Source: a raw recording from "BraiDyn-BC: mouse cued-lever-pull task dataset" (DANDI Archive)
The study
Water-restricted, head-fixed mice learn over 15 sessions to pull a lever with the right forelimb within 1 s of a tone and hold it for a water drop, while the dorsal cortex is imaged.

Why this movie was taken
It is one of many sessions collected to link cortex-wide activity to behaviour during learning; nobody chose it for what it shows. Female VG1-GC#99 (VGluT1-Cre::Ai162), awake, training day 2. GCaMP6s in excitatory neurons reports population calcium through intact skull, not single cells. Left panel: blue-excited fluorescence, fixed contrast. Right: blue minus violet dF/F (brighter = more active; -10.4% to +29.7%), against each pixel's 25th percentile in this clip; some vessel signal remains. Olfactory bulbs top, visual cortex bottom, left hemisphere left. 199 frames, 0-59.4 s, about 0.3 s each (9 raw frames averaged); scale not recorded. Tones (0.2 s): 3.8 and 42.9 s missed; 9.5, 29.3, 47.6 s followed by successful pulls; water 10.5, 30.1, 48.4 s. Pulling bouts: 5.7, 10.5-23.3, 24.9-25.3, 30.0-38.9, 48.4-56.2, 57.5-59.4 s. Main lick contacts: 4.0-5.5, 9.7-25.4 (with gaps), 29.4-44.6, 47.8-59.4 s (with gaps).

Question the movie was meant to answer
Does activity across the dorsal cortex change around tones, pulls, licking and water, and if so where and when?

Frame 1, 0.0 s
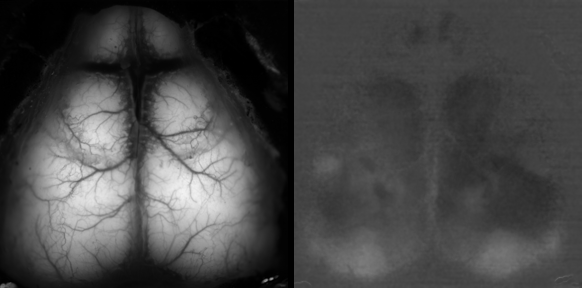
The dorsal cortex of an awake mouse lies under intact skull, both hemispheres in view from the frontal motor areas behind the olfactory bulbs, through somatosensory cortex, to visual cortex at the back. Its glutamatergic neurons carry GCaMP6s. When they fire, calcium enters through voltage-gated channels and synaptic receptors, and the sensor brightens. Each point sums many cell bodies, dendrites and axons, and GCaMP6s decays over roughly a second, so brief volleys are smeared. Blood in the dark surface vessels absorbs light, so the violet-corrected map is the better guide to activity.

In other work, licking and forelimb movements recruit motor and somatosensory cortex on both sides, with forelimb control weighted to the opposite hemisphere, here the left for the right paw. The experiment asks whether tone, pull, licking and water evoke such patterns at this early stage of learning.

At this moment the mouse has no logged tone, pull or lick. Frontal motor cortex and much of lateral somatosensory cortex, especially on the right, sit at or just below their baseline, while visual cortex is modestly active on both sides, with a small active patch in left lateral somatosensory cortex. This looks like quiet wakefulness with spontaneous posterior activity, though whisking or unlogged posture changes cannot be excluded.

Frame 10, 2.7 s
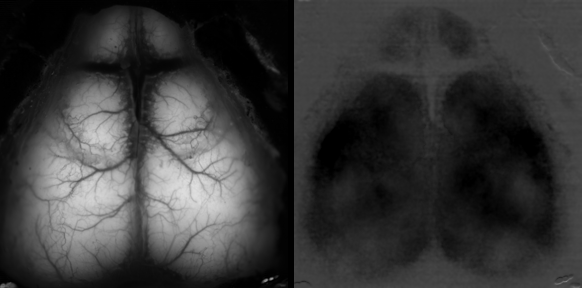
The excitatory cortex swings between quiet and active states with no tone or pull, and one rebound coincides with a brief lick contact at 1.1-1.3 s. By 0.6 s visual activity has faded and the lateral somatosensory areas of both hemispheres have dropped well below baseline, while two medial frontal patches and a left lateral focus stay relatively active. The troughs last through 0.9 s, then most of the cortex rebounds by 1.2 s, as the tongue touches the spout. The vessels and midline sinus brighten too, so part of that rise may be uncorrected blood or motion signal. Left somatosensory cortex is still mildly active at 1.8 s, then nearly the whole dorsal cortex sinks by 2.7 s, deepest laterally on both sides, after licking has stopped.

The near mirror symmetry suggests shared drive, probably callosal, thalamic or neuromodulatory. Falling signal probably means fewer neurons firing while calcium is cleared, but cannot distinguish inhibition from lost excitation. The lick may explain the rebound; the rest is spontaneous or follows unrecorded movement. A response to the 3.8 s tone must exceed this restless baseline.

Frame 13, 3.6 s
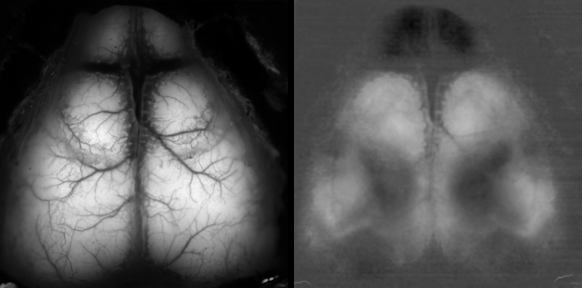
The excitatory cortex leaves its trough in an ordered burst. At 3.0 s lateral somatosensory cortex is still falling while the midline begins to recover. By 3.3 s medial frontal and midline posterior cortex are lifting, and small posterolateral patches, probably whisker or neighbouring sensory cortex, rise above baseline in both hemispheres. By 3.6 s frontal motor cortex has surged by about 15-18% on both sides, joined by broad posterolateral fields, while somatosensory-parietal cortex between them stays low, lowest on the right, and the olfactory bulbs have dropped.

The surge takes about 0.3 s and also brightens the unratioed fluorescence. The sinus rises only slightly more than the cortex beside it and the tributary veins do not stand out, so synchronous firing is more likely than blood signal.

The posterolateral rise precedes the 3.8 s tone. With 0.3 s averaging, the latest frame could include tone onset, but a pure tone response is unlikely. Logged licking starts at 4.0 s, so arousal, whisking or preparation to lick is a plausible source. The bilateral pattern shows no clear forelimb bias.

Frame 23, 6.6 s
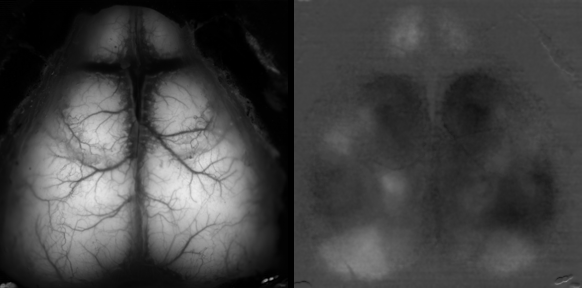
The frontal burst collapses within 0.6 s, and activity shifts to lateral and posterior cortex as the mouse licks. The missed tone at 3.8 s evokes no distinct surge: by 4.2 s frontal and posterolateral cortex are already near baseline. That fall is fast for GCaMP6s, so blood or motion signal may have sharpened it. The sinus and its tributary veins then brighten, fading by 6.0 s, which is uncorrected vascular signal rather than firing.

During licking, a bilateral anterolateral band, probably mouth and forelimb sensorimotor cortex, rises by 5.1 s while medial frontal cortex stays low. Visual cortex rises too, perhaps with arousal. Around the unrewarded pull at 5.7 s, paired medial somatosensory-parietal patches strengthen, peaking near 6.0 s, but they began during licking, so posture or limb movement may contribute.

By 6.6 s most of the cortex has sunk. The surviving anterolateral and parietal patches are stronger on the left, which fits right-paw use only weakly, because left visual cortex is also stronger.

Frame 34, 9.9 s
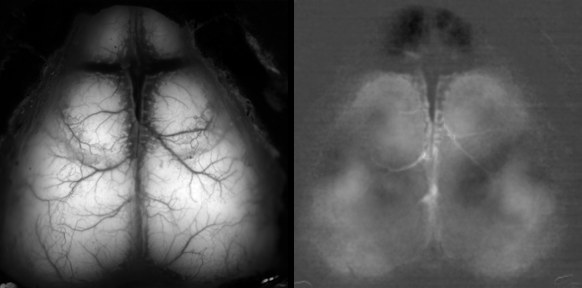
The excitatory cortex turns from a deep lateral trough to a medial frontal and posterolateral state before the 9.5 s tone. Between 6.6 and 7.8 s, with no licks logged, anterolateral sensorimotor cortex falls far below baseline on both sides, probably as mouth and forelimb drive lapses. From 7.8 s, paired medial frontal patches rise, and posterolateral cortex joins by 8.4 s, both stronger on the right. They persist to 9.3 s while the anterolateral fields stay low and the olfactory bulbs sink. The pairing resembles the 3.3-3.6 s burst and fits whisker motor and barrel cortex engaged together, perhaps by whisking, though no whisker record confirms it.

By 9.9 s, after tone and lick onset at 9.7 s, the anterolateral trough has filled and activity covers most of frontal cortex, while the medial patches lose contrast. Licking recruitment is likely, but the tone is inseparable at this timing. Bright veins and sinus show that blood or motion signal inflates the rise. The logged reward and pulling bout at 10.5 s are still ahead.

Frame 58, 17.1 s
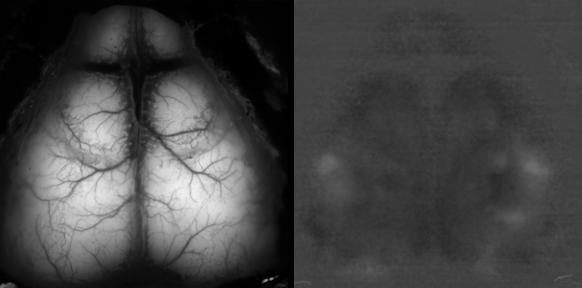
The rewarded cortex moves from broad sensorimotor activation to a quiet state with small lateral foci. By 11.1 s, 0.6 s after water, frontal and anterolateral sensorimotor cortex is strongly active on both sides, with medial somatosensory and visual areas, but most of that rise was already under way before the drop at 10.5 s. The medial frontal and posterolateral fields that led before the tone are now relative troughs, suggesting that a possible whisking state gives way to licking and limb movement. Water, pulling and licking overlap, so their contributions cannot be separated, and bright veins inflate the rise.

Frontal activity fades by 12.0 s, outlasted by paired medial parietal or trunk and hindlimb patches. The left is slightly stronger until 11.7 s, which fits right-limb input; from 12.9 s the right leads, more as posture would predict. A right strip in front, probably forelimb cortex, stays strong through 13.5 s. The olfactory bulbs rise, perhaps with sniffing or blood signal.

By 15.9-17.1 s most cortex is near baseline, although pulling and licking continue, so the response is transient. Lateral somatosensory foci persist, flaring on both sides at 16.2 s, perhaps with face or whisker input.

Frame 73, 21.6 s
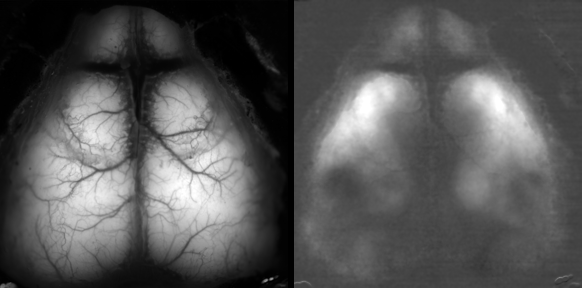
The sensorimotor cortex leaves its post-reward quiet and surges again without a new tone or water drop. From 18.0 to 19.2 s, activity is mostly confined to lateral somatosensory fields, strongest in a patchy right-hemisphere focus, while posterolateral visual areas dip; whisker, face or limb input could drive this. A weak anterolateral rise follows at 19.5-19.8 s. By 21.0 s, paired medial parietal or trunk and hindlimb patches have risen, again stronger on the right, along with the olfactory bulbs.

Within the next 0.6 s, anterolateral frontal and mouth-forelimb cortex fires strongly on both sides, climbing from about 5% to 28%, while medial frontal cortex stays lower and lateral somatosensory troughs remain behind it. The veins and sinus, bright at 20.1 s, are now dark, so blood signal is unlikely to explain the surge.

Lick contacts pause from 21.0 s, and the surge starts inside that pause, so tongue contact cannot have started it. Preparation for the next lick bout, or mouth and jaw movement that misses the spout, fits the near symmetry better than right-paw pulling alone. Its size, about twice that at 11.1 s, weakens the case that reward itself drove the earlier surge.

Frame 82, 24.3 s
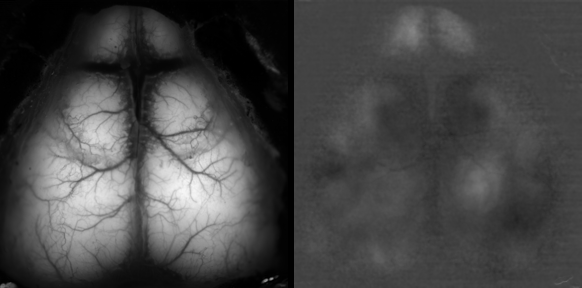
The sensorimotor cortex hands its activity from anterolateral mouth-forelimb areas to medial parietal or trunk-hindlimb areas, then falls quiet. The anterolateral surge reaches its maximum, about 30%, at 21.9 s as lick contacts resume, then fades to about 11% by 23.4 s, a rate that allows for falling firing plus GCaMP6s decay. Meanwhile the paired parietal patches strengthen and, by 23.4 s, join the lateral band through a curved strip, probably limb somatosensory cortex. Veins and sinus brighten at 22.5 and 23.4 s, inflating the peak, but the right patch persists after they darken, so neural activity probably contributes.

As after the first reward, parietal activity outlasts frontal activity, now without a new reward, which suggests a recurring movement pattern, perhaps licking or pulling followed by a postural adjustment. The pulling bout ends at 23.3 s and the lick bout at 23.6 s, and most cortex drops by 24.0-24.3 s, consistent with lost limb or mouth drive, which cannot be separated here; vascular fading sharpens the fall.

By 24.3 s medial frontal cortex is below baseline on both sides. The right parietal focus survives, ipsilateral to the pulling paw, and the olfactory bulbs stay elevated, perhaps with sniffing.

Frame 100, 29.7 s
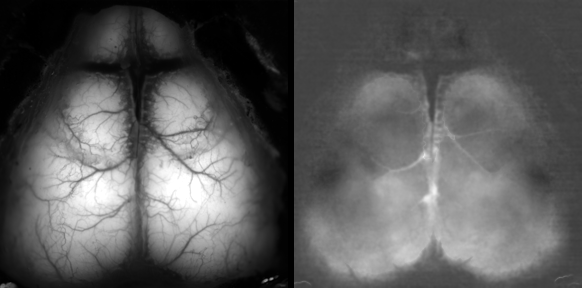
The excitatory cortex falls into a lateral trough once licking stops, fires a medial frontal burst, then switches to widespread activity around the 29.3 s tone. The right parietal focus peaks near the unrewarded pull at 24.9-25.3 s and is gone by 26.1 s; being ipsilateral to the pulling paw, it again fits posture better than forelimb command.

After licks end at 25.4 s, mouth-forelimb sensorimotor cortex sinks deeply on both sides by 26.7 s, as in the 5.5-9.7 s lick-free gap, which strengthens the link to lapsed orofacial drive. At 27.3 s medial frontal cortex surges to about 14% together with posterolateral barrel-level fields, while the mouth areas stay low. This repeats the 3.6 and 8.4-9.3 s pairing, but 2 s before the tone and while the body was nearly still, so whisking or spontaneous firing fits better than tone or gross movement. Visual cortex then brightens, left first, and is bilateral by 28.5 s, perhaps through arousal or visual input.

Licking resumes at 29.4 s, and by 29.7 s frontal, parietal and visual areas are active. This precedes water and the logged pull, leaving tone, licking, arousal or movement preparation as sources. Bright veins and sinus inflate the rise.

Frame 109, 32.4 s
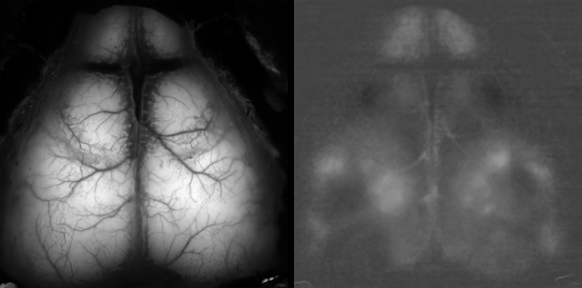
The rewarded pull recruits sensorimotor cortex broadly, and the medial parietal or trunk-hindlimb response is strongly left-sided. The left patch brightens by 30.0 s, around pull onset and water at 30.1 s, and reaches about 29% at 30.3-30.6 s against 18% on the right, as anterolateral mouth-forelimb cortex and small posterolateral fields surge on both sides. Lateral somatosensory cortex stays low between them. On the right, the strip in front, probably forelimb cortex, exceeds its left partner.

Frontal activity fades by 31.5 s, while the left patch outlasts it and weakens by 32.4 s. Because it persists when the veins and sinus darken at 31.2-31.5 s, neural firing is the better explanation. The first reward also began with a slight left parietal lead before switching right, so right-limb input at the pull followed by a variable posture could explain both.

By 32.4 s small lateral somatosensory foci emerge bilaterally and the olfactory bulbs remain raised, perhaps with sniffing. A small frontal patch dips about 2% below baseline on both sides, but the more lateral mouth area stays slightly active while licking continues. This shallow dip is unlike the 10% mouth-area troughs of the lick-free gaps.

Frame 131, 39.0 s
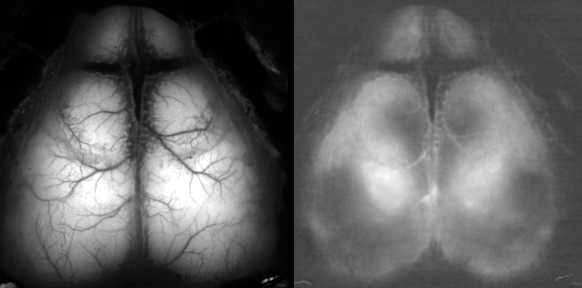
The sensorimotor cortex drops into post-reward quiet, then builds another anterolateral-to-medial parietal sequence without a new tone or water drop. At 33.6-34.5 s activity is mostly limited to small lateral somatosensory foci, probably face or whisker areas, although licking and pulling continue. Around 34.8-35.7 s, parietal and limb patches rise, strongest in right forelimb-level cortex, and the olfactory bulbs climb.

By 36.9 s, mouth-forelimb bands fire on both sides, reaching about 15% at 37.2 s, while medial and posterior cortex sits at or below baseline; the veins and sinus are not bright, so firing is the likely source. Activity then spreads medially, and by 39.0 s both trunk-hindlimb patches are strong, slightly more on the left, with medial frontal troughs. Bright vessels inflate this rise.

The repeat favours a recurring licking-then-posture pattern over reward itself. Activity is still climbing at 39.0 s although the pulling bout was logged as ending at 38.9 s. The cortical decline seen at 23-24 s therefore does not follow the end of pulling as a rule; here licking continues, whereas there it stopped too.

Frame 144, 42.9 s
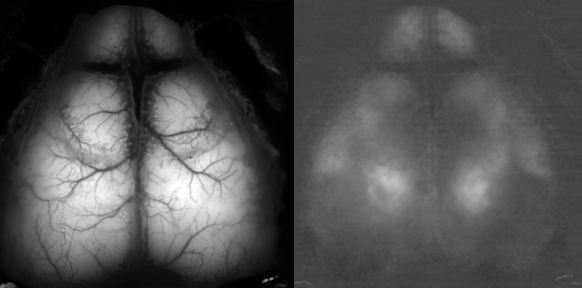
The paired medial parietal or trunk-hindlimb areas outlast the pulling bout, while activity elsewhere subsides toward baseline. Both patches reach a plateau at 39.3-40.5 s, about 30% on the left and 21-27% on the right, after the bout's logged end at 38.9 s and in a spell of above-average body movement. They then weaken over about 3 s, longer than GCaMP6s decay alone should allow, and stay bright when the veins and sinus darken at 40.2 and 41.7 s. Sustained firing is therefore likely, perhaps from hindlimb loading or a held posture after lever release.

The mouth-forelimb bands stay moderately active, about 8-12%, until 42.6 s while licking continues, and the lateral somatosensory troughs fill toward baseline by 42.9 s. As the patches dim they break into smaller foci, the left forming a ring around a dimmer core. The two sides are nearly equal by 42.9 s, which could reflect a more even body load.

The frame at the missed 42.9 s tone shows no broad surge, but it is too early to judge a response.

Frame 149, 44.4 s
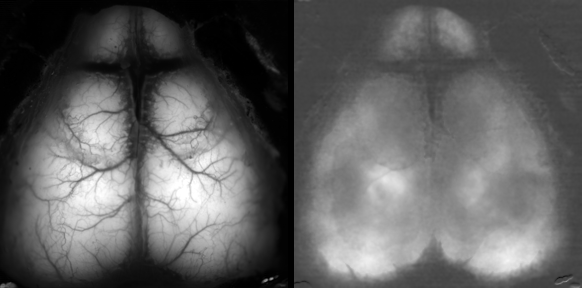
The excitatory cortex answers the missed tone with no frontal surge, then shifts activity back to visual cortex. Within 0.3 s of the tone the mouth-forelimb bands fade and frontal cortex stays near baseline through 43.5 s, although licking continues. This fits a failure to engage a pull, but the bands were already fading, so a tone effect is not established.

Visual cortex dips slightly at 43.5 s, then rises on both sides from 43.8 s, left first, and reaches about 25% by 44.4 s. Bright veins and sinus inflate the early part, but visual cortex keeps brightening as they darken, so firing probably drives it. Starting about 0.9 s after the tone, it is late for a direct sound response; arousal or visual input is more likely.

On the right, the parietal patch dims by 43.5 s while a limb strip links it to lateral cortex. Both sides then recover, and the left patch is clearly stronger by 44.4 s, so the near balance at the tone was brief.

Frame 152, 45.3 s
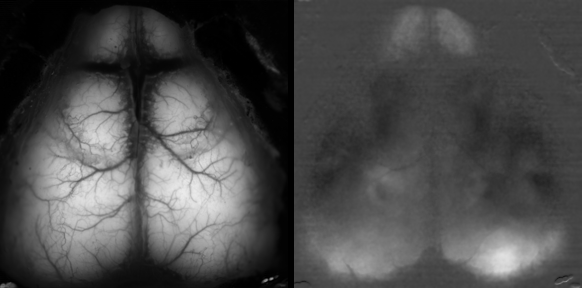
The sensorimotor cortex falls below baseline on both sides as licking stops, while right visual cortex stays active. Right visual cortex peaks near 44.7 s and remains bright at 45.3 s as the left fades, reversing the earlier left lead. A global arousal signal should be more even, so this asymmetry points toward visual input or eye movement, perhaps through the left eye, but neither was recorded.

The parietal patches hold through 44.7 s, then fade. By 45.3 s the left keeps only a faint partial ring and the right is near baseline. After the lick bout ends at 44.6 s, left lateral somatosensory cortex dips first, by 45.0 s; within another 0.3 s both lateral fields and frontal motor strips have slipped a few percent below baseline. This repeats the onset of the troughs after earlier lick gaps, supporting lost orofacial drive. Pulling had ended nearly 6 s before, so lever release cannot explain this fall. The drop is fast for GCaMP6s, so blood or motion signal may deepen it.

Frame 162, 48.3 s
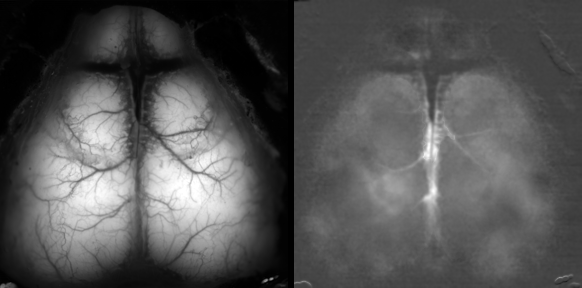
The excitatory cortex passes from a lick-free trough into a medial frontal and posterolateral state before the 47.6 s tone, then levels out as licking resumes. Anterolateral sensorimotor cortex is deeply low from 46.2 to 47.1 s, while visual activity fades. From 46.2 s medial frontal cortex lifts on both sides. By 47.4 s it reaches about 14% together with paired posterolateral fields, probably barrel cortex, while the olfactory bulbs fall. This is the fourth such pairing, after 3.6, 8.4-9.3 and 27.3 s, each with little or no licking. With veins dark and the body nearly still, spontaneous firing, perhaps with whisking, fits better than a tone response or gross movement.

At 47.7 s, around the tone, the left posterolateral field has faded but the right persists, possibly reflecting uneven whisker input. By 48.3 s, after licking starts at 47.8 s, the trough has filled and medial frontal patches no longer stand out, leaving weak, broad activity and a left parietal patch. Veins and sinus brighten within about 0.3 s of lick onset, as at the bouts starting near 4.0, 9.7 and 29.4 s, which suggests blood or head-motion signal tied to movement. Recruitment before the pull and water at 48.4 s therefore remains uncertain.

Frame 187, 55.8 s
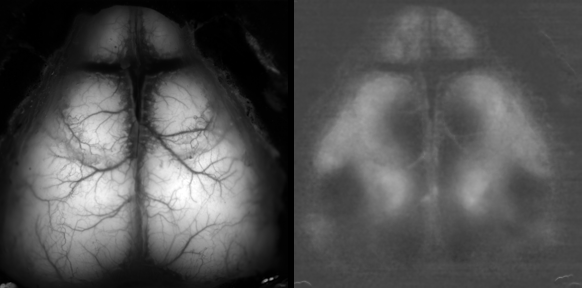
The sensorimotor cortex follows the third reward with limb-related activity, quietens, then surges again without a new tone or water drop. Frontal cortex rises only modestly, to about 10% at 48.6-48.9 s with bright veins, and is near baseline by 49.5 s, 1.1 s after water. The left parietal or trunk-hindlimb patch is then strong, while the right hemisphere is brightest more anterolaterally, probably in forelimb cortex, the same side difference as just after the second reward. By 50.7 s the parietal patches are paired, and they persist at 52.2 s with veins dark while medial frontal and visual cortex sink, so local firing is likely.

The right patch nearly fades at 52.8-53.1 s, then both expand along limb strips, peaking near 54.9 s. Mouth-forelimb bands are strongest at 55.5-56.1 s, around brief licking at 55.4-55.8 s, flanked by medial frontal and lateral somatosensory troughs; mildly bright veins add little. Parietal activity leads here, so the anterolateral-to-parietal order proposed earlier is not fixed. Licking, pulling and posture probably combine variably, and the olfactory bulbs, highest near 52.2-54.6 s, may reflect sniffing.

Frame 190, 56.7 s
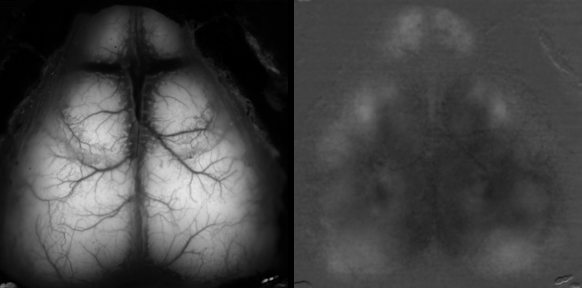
The sensorimotor cortex shuts down from the medial limb areas outward as licking stops at 55.8 s and the pulling bout ends at 56.2 s. The parietal or trunk-hindlimb patches weaken first: by 56.1 s the left is an arc around a dimmer core and the right has narrowed, while mouth-forelimb bands stay strong. Those bands then fade, and by 56.7 s much of medial and parietal cortex is below baseline, leaving small anterolateral foci on both sides. Visual cortex rises bilaterally in this last step, perhaps with arousal or visual input.

The two behaviours end within 0.4 s, so lost limb, postural and orofacial drive could all contribute. Sensorimotor cortex also fell near 24 s, when licking and pulling both stopped, and after 44.6 s, when only licking stopped, but not at 38.9 s, when pulling stopped and licking went on. The end of licking is therefore the more consistent companion of these falls, although the medial start here hints at limb input fading first. The fall is fast for GCaMP6s, and veins switch from bright to dark, so blood or motion signal probably deepens it. The olfactory bulbs stay elevated, suggesting control separate from limb cortex.

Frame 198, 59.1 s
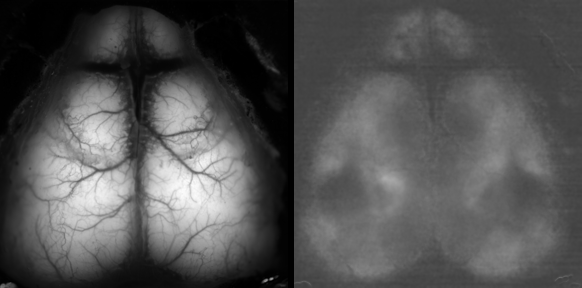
The sensorimotor cortex deepens its trough during the lick gap of 55.8-57.4 s, then re-engages as licking resumes and a new pulling bout starts at 57.5 s, without tone or water. By 57.0-57.3 s the trough has spread into both lateral somatosensory fields, darkest on the right, and the anterolateral foci shrink while visual cortex stays active. The trough thus comes to resemble those of the earlier lick gaps, which favours lost orofacial drive as one cause.

By 57.6 s the trough has largely filled and mouth-forelimb bands are rising on both sides. They persist when the veins darken at 58.2 s, so firing likely contributes. Parietal patches and limb strips follow. The left patch is strongest at 58.8-59.1 s, outlasting the second vein brightening, which fits right-limb input or asymmetric posture. Visual cortex also broadens, perhaps with arousal, while lateral somatosensory troughs remain.

The anterolateral-to-parietal order returns, supporting movement over reward as the common driver, though licking and pulling remain inseparable. The olfactory bulbs dip to baseline at 57.6-58.2 s and recover.

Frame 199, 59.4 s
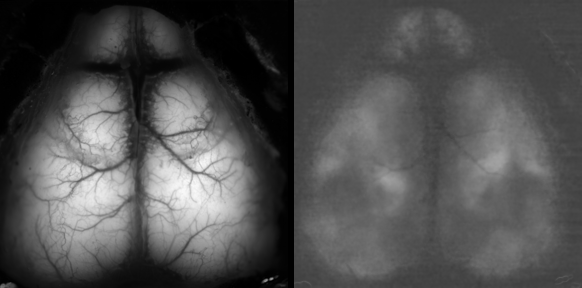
The limb somatosensory cortex strengthens on the right as the clip ends, with pulling and licking still logged. Within 0.3 s a compact right focus brightens in front of and lateral to the level of the left parietal patch, probably in forelimb or neighbouring limb cortex, while the left patch holds. The veins and sinus darken at the same time, so added firing is more likely than blood signal. A similar offset pairing, left parietal with right forelimb-level activity, followed the second and third rewards. It suggests uneven limb loading, perhaps with the left forepaw bracing while the right pulls. The right lateral somatosensory trough partly fills, and visual cortex changes little.

Across the clip, dorsal cortex changes most consistently with movement. Mouth-area cortex falls below baseline in every lick-free gap longer than about 1 s and stays near or above baseline once the longer lick bouts are under way; parietal areas engage with or without reward. Neither missed tone evokes a distinct surge; with three rewarded trials and overlapping behaviours, tone and water effects remain unresolved.

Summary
Glutamatergic neurons drive one another across connected cortical areas, and GCaMP6s reports their summed calcium, smeared over about a second. At 0.0 s, with no logged behaviour, visual cortex is modestly active while the right lateral somatosensory field is low. The cortex then alternates between states. In lick-free pauses, mouth-area sensorimotor cortex sinks on both sides (0.9, 3.0, 7.8, 28.8, 46.2 s), and medial frontal and posterolateral areas, probably whisker motor and barrel cortex, can rise together (3.6, 8.4-9.3, 27.3, 47.4 s). Mouth-forelimb and medial parietal, probably trunk-hindlimb, areas engage around licking and pulling, with reward (11.1, 30.6, 49.5 s) and without new reward (21.9, 36.9-39.6, 55.8, 58.8-59.4 s). Between these episodes activity shrinks to small lateral somatosensory foci, as at 17.1 s during pulling and licking. Many patterns are bilateral, consistent with shared callosal, thalamic or neuromodulatory drive, but parietal activity often favours one side. Veins and sinus brighten as the longer lick bouts begin (4.2, 9.9, 29.7, 48.0 s), so blood or motion signal inflates those rises.

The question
Partly. Activity clearly changes around behaviour, most reliably with licking: mouth-area cortex falls below baseline in every lick gap longer than about 1 s and recovers when licking resumes. Baseline here is each pixel's 25th percentile in a clip with much licking, so the trough may be a resting level rather than active inhibition. Mouth-forelimb cortex rises on both sides near rewarded pulls (11.1, 30.6 s; weakly at 48.9 s), and medial parietal patches often outlast it (13.5, 32.1 s). The largest frontal surge, about 30% at 21.9 s, has no tone or water and starts before lick contacts resume, favouring movement or its preparation over reward. Pulling is a looser companion: cortex is quiet at 17.1 s during a bout and still rising at 39.0 s after one ends. Missed tones evoke no distinct surge (4.2, 43.5 s). Rises near successful tones coincide with lick onset and vascular signal. With three rewarded trials, tone, water, licking and pulling cannot be separated.

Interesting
1. Medial frontal and posterolateral cortex rise together in four pauses (3.6, 8.4-9.3, 27.3, 47.4 s) while mouth cortex is low or lags and the body moves little. Three fall within about a second of a tone, but one comes 2 s before, so the link may be to the pause rather than the tone. In other work whisker deflection excites whisker areas and briefly suppresses tongue-jaw cortex, helping to withhold licking (PMC8285666). The pairing is fairly certain; its cause is a guess. Whisker and pupil video, with many randomly timed tones, would test it.

2. Limb activity is offset between hemispheres: within about a second of the second and third rewards, the left medial parietal patch exceeds the right (29 versus 18% at 30.6 s), while right forelimb-level cortex exceeds the left. After the first reward a smaller left parietal lead at 11.7 s switches to the right by 12.9 s. Bracing with the left forepaw during a right-paw pull could explain this. The asymmetry is clear here, its meaning a guess; in this mouse's next session the right patch leads after reward. Paw-force sensors and somatotopic mapping would test it.

3. The olfactory bulbs are raised during several post-reward periods (21.0-24.3, 32.4, 52.2-54.6 s) and fall in lick-free pauses, including before some tones (9.3, 47.4 s). Sniffing could contribute, with low confidence: excitatory bulb neurons or cortical feedback axons might carry it, and blood signal remains possible. Respiration recording and a calcium-insensitive fluorophore control would test this.

